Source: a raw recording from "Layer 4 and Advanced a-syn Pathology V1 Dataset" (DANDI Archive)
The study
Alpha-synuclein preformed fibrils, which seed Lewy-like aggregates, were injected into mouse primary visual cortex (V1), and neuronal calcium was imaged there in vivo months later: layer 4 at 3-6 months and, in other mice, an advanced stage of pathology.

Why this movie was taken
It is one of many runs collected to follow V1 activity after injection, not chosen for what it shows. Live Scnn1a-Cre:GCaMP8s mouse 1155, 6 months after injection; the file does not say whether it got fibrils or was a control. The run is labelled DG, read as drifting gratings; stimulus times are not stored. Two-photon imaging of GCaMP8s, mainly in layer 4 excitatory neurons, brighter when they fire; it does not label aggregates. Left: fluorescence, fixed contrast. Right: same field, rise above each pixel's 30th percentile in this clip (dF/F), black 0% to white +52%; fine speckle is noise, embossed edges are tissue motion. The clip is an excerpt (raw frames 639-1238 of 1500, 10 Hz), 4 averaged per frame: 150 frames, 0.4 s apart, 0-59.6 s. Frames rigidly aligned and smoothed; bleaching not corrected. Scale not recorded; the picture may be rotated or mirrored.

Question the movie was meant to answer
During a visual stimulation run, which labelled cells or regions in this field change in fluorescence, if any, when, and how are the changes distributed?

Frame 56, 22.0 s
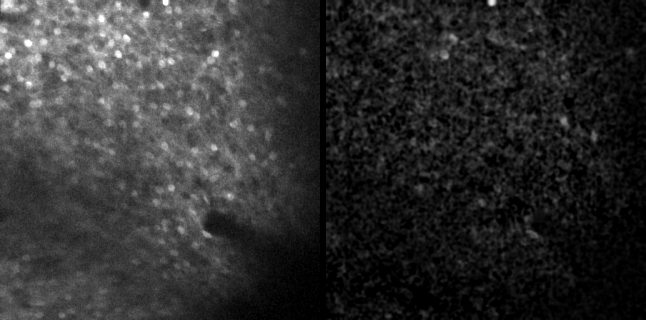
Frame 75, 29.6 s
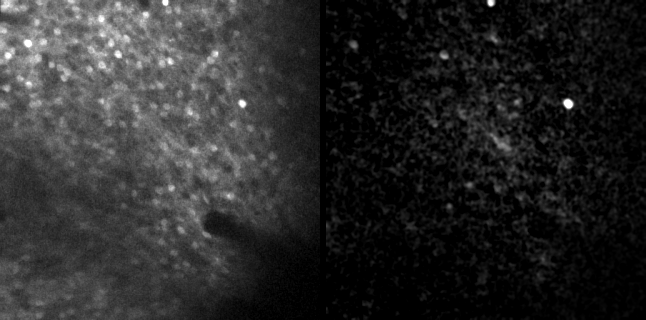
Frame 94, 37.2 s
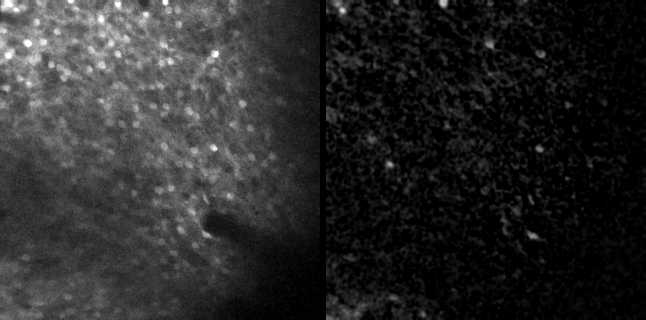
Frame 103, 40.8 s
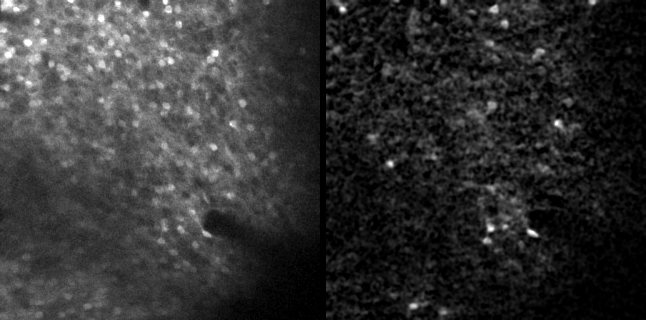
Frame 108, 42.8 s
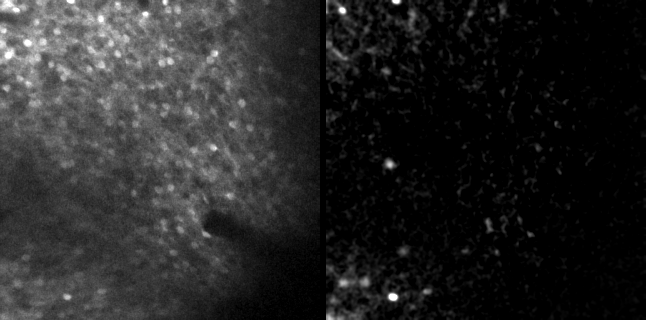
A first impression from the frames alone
One layer 4 neuron stays active for over 7 s, with renewed rises close to the neuropil lulls. Seen: this soma rises from baseline at 27.6 s to full height by 28.4 s. It leaves the dF/F range, returns to full height at 31.6 s, steps down, rises again at 35.2 s and is near baseline by 37.2 s. Other neurons lose their signal within about 1 s (20.8 s, 48.8-50.0 s). The renewed peaks fall near the diffuse lulls at about 31 and 35 s, so shared brightness or focus cannot drive them. Inference: repeated bursting, possibly at one phase of a stimulus cycle such as an off response, or an intrinsically hyperactive cell. Slow calcium clearance alone does not explain the new rises. Nothing links the cell to pathology.

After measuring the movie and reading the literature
One visual neuron fired in repeated bursts
One nerve cell in a mouse's visual cortex lit up for about eight seconds with at least one clear renewed surge, and since 63 of 442 bright cells in five other recordings did something similar, it is not exceptional here, though whether the picture on the screen, the animal's state or disease drove it could not be tested.

What cannot be tested comes first. The files hold no stimulus times, behaviour, spikes or group identity, and this field could not be found in the same mouse's two other runs. The cause of this event, and any link to fibrils, is therefore untested.

What is seen is one neuron. It switches on at 28 s and stays bright for about eight seconds. The signal reaches about 0.88 dF/F above its surroundings, sags to 0.58 at 30.4 s, and returns to 0.89 at 31.6 s. It falls to 0.37 at 34.0 s, rises modestly at 35.2 s and collapses. A fine process lights with the soma. The display clips the brightest pixels, but the unclipped rim shows the same two tall peaks while 71 neighbouring regions stay flat. Averaging, alignment and excerpting could blunt such a pattern but not create it. I infer renewed firing. The third rise is weak, being under 2 SD from neighbours and coinciding with a brighter field.

Two of the reader's supports fail. Only 2 of 20 bright regions are as brief as 1.2 s; the median width is 2.8 s. And the 35.2 s peak falls on a local high of the field, not a lull.

The cell is notable within its clip: it is the widest of those 20. It is not exceptional in the dataset. With a criterion that gave no false call in 8,840 simulated decays, 63 of 442 bright cells in five other movies had bouts of at least 6.5 s with a renewed rise, including 16 of 84 in a run of this mouse without gratings. My earlier, looser count was too generous. The measure is also less kind at its edge: a 25% re-rise threshold leaves 49 of 442 and excludes the target itself. One mouse contributed only 1 of 46. Motion was not checked cell by cell there, and all mice come from a fibril study, so this shows that the behaviour is common here, not that it is normal in health.

The field has a 4.0 s rhythm, similar in phase across the tissue, which may be the grating cycle. The target's peaks and rises have no significant preferred phase, but six events give little power. The other grating runs showed no such rhythm. A stimulus response, OFF or preferred-direction, is unsupported but open.

The nearest paper opened reports raised spontaneous activity with unchanged calcium kinetics after fibril seeding in another cortical area. It does not measure such bouts. That neurons fire in multi-second bouts is established knowledge. What is new is only this example. Ordinary sustained firing is the best explanation, at about 75%.

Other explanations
1. Stimulus-driven firing, including OFF response (about 13%). Needed test: trial alignment; cannot be run. For: the field carries a 4.0 s rhythm (0 of 500 surrogates as strong), possibly a grating cycle; target peaks fall within 3.2-0.8 s of the cycle (R=0.51). Against: this clustering is not significant (p=0.22, n=6), rise steps R=0.17 (p=0.83), target 4 s modulation at the 40th percentile of ROIs. Low power; not excluded. The rhythm was absent by this test in the four other grating runs.
2. Fibril-related or intrinsically hyperactive cell (about 8%). Needed tests: aggregate label, control mice; neither available. Nothing for it specifically; commonness in all movies speaks against a special cell, but not against a pathology shared by all mice.
3. Slow calcium clearance alone (under 2%): contradicted by the unclipped second rise.
4. Motion, focus, clipping, shared brightness (about 2%): rigid shift, neighbours and rim speak against it for the first two peaks; the third rise may be partly shared. Axial motion was judged only by image correlation.

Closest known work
Nearest opened: PMC8643497 (opened in part): two-photon calcium imaging of layer 2/3 somatosensory cortex nine months after striatal fibril seeding; higher spontaneous activity, larger transients, unaltered decay kinetics. Same: fibril model, in vivo imaging. Differs: area, layer, known controls, isolated transients instead of long bouts.
PMC10060165 (opened in part): jGCaMP8 in mouse V1 with gratings; layer 2/3, lightly anaesthetised, no pathology; V1 decay value not obtained.
PMC6971207 (opened in part): Scnn1a layer 4 calcium responses to gratings; one-photon endoscope; passages read do not describe multi-second bouts.
PMC11785254 (opened in part): cortical hyperexcitability after fibrils; passages read concern motor cortex spiking.
PMC7092962 (opened in part): grating responses by depth to layer 4; no bout durations in passages read.
PMC4537103 (not opened): V1 rebound depolarisation; lead only.
Left as new: only this individual example. No opened paper was found to measure multi-second layer 4 bouts; that they are an ordinary kind of activity is established knowledge, not a citation.

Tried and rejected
Clipping: core clipped, unclipped rim keeps both main peaks. Drift: at most 0.5 px. Single smooth decay: rejected. Processing: averaging 4 raw frames (0.4 s), 0.5 px smoothing and a 2 px rigid alignment could blunt fast peaks but not create a dip and re-rise lasting over 1 s in one cell; the per-clip baseline and white limit only flatten the right panel, so I used the left. The 60 s excerpt (600 of 1500 frames) truncates the earlier activity at 0 s and cannot show how often the bout recurs. Two-photon single plane, no projection. Cycle locking: not significant, low power. Cell matching to other runs: failed against a working control. Loose re-rise count: replaced by stricter one. Partner at y=206, x=124 (r=0.70) not pursued, so a small coactive group is not excluded.

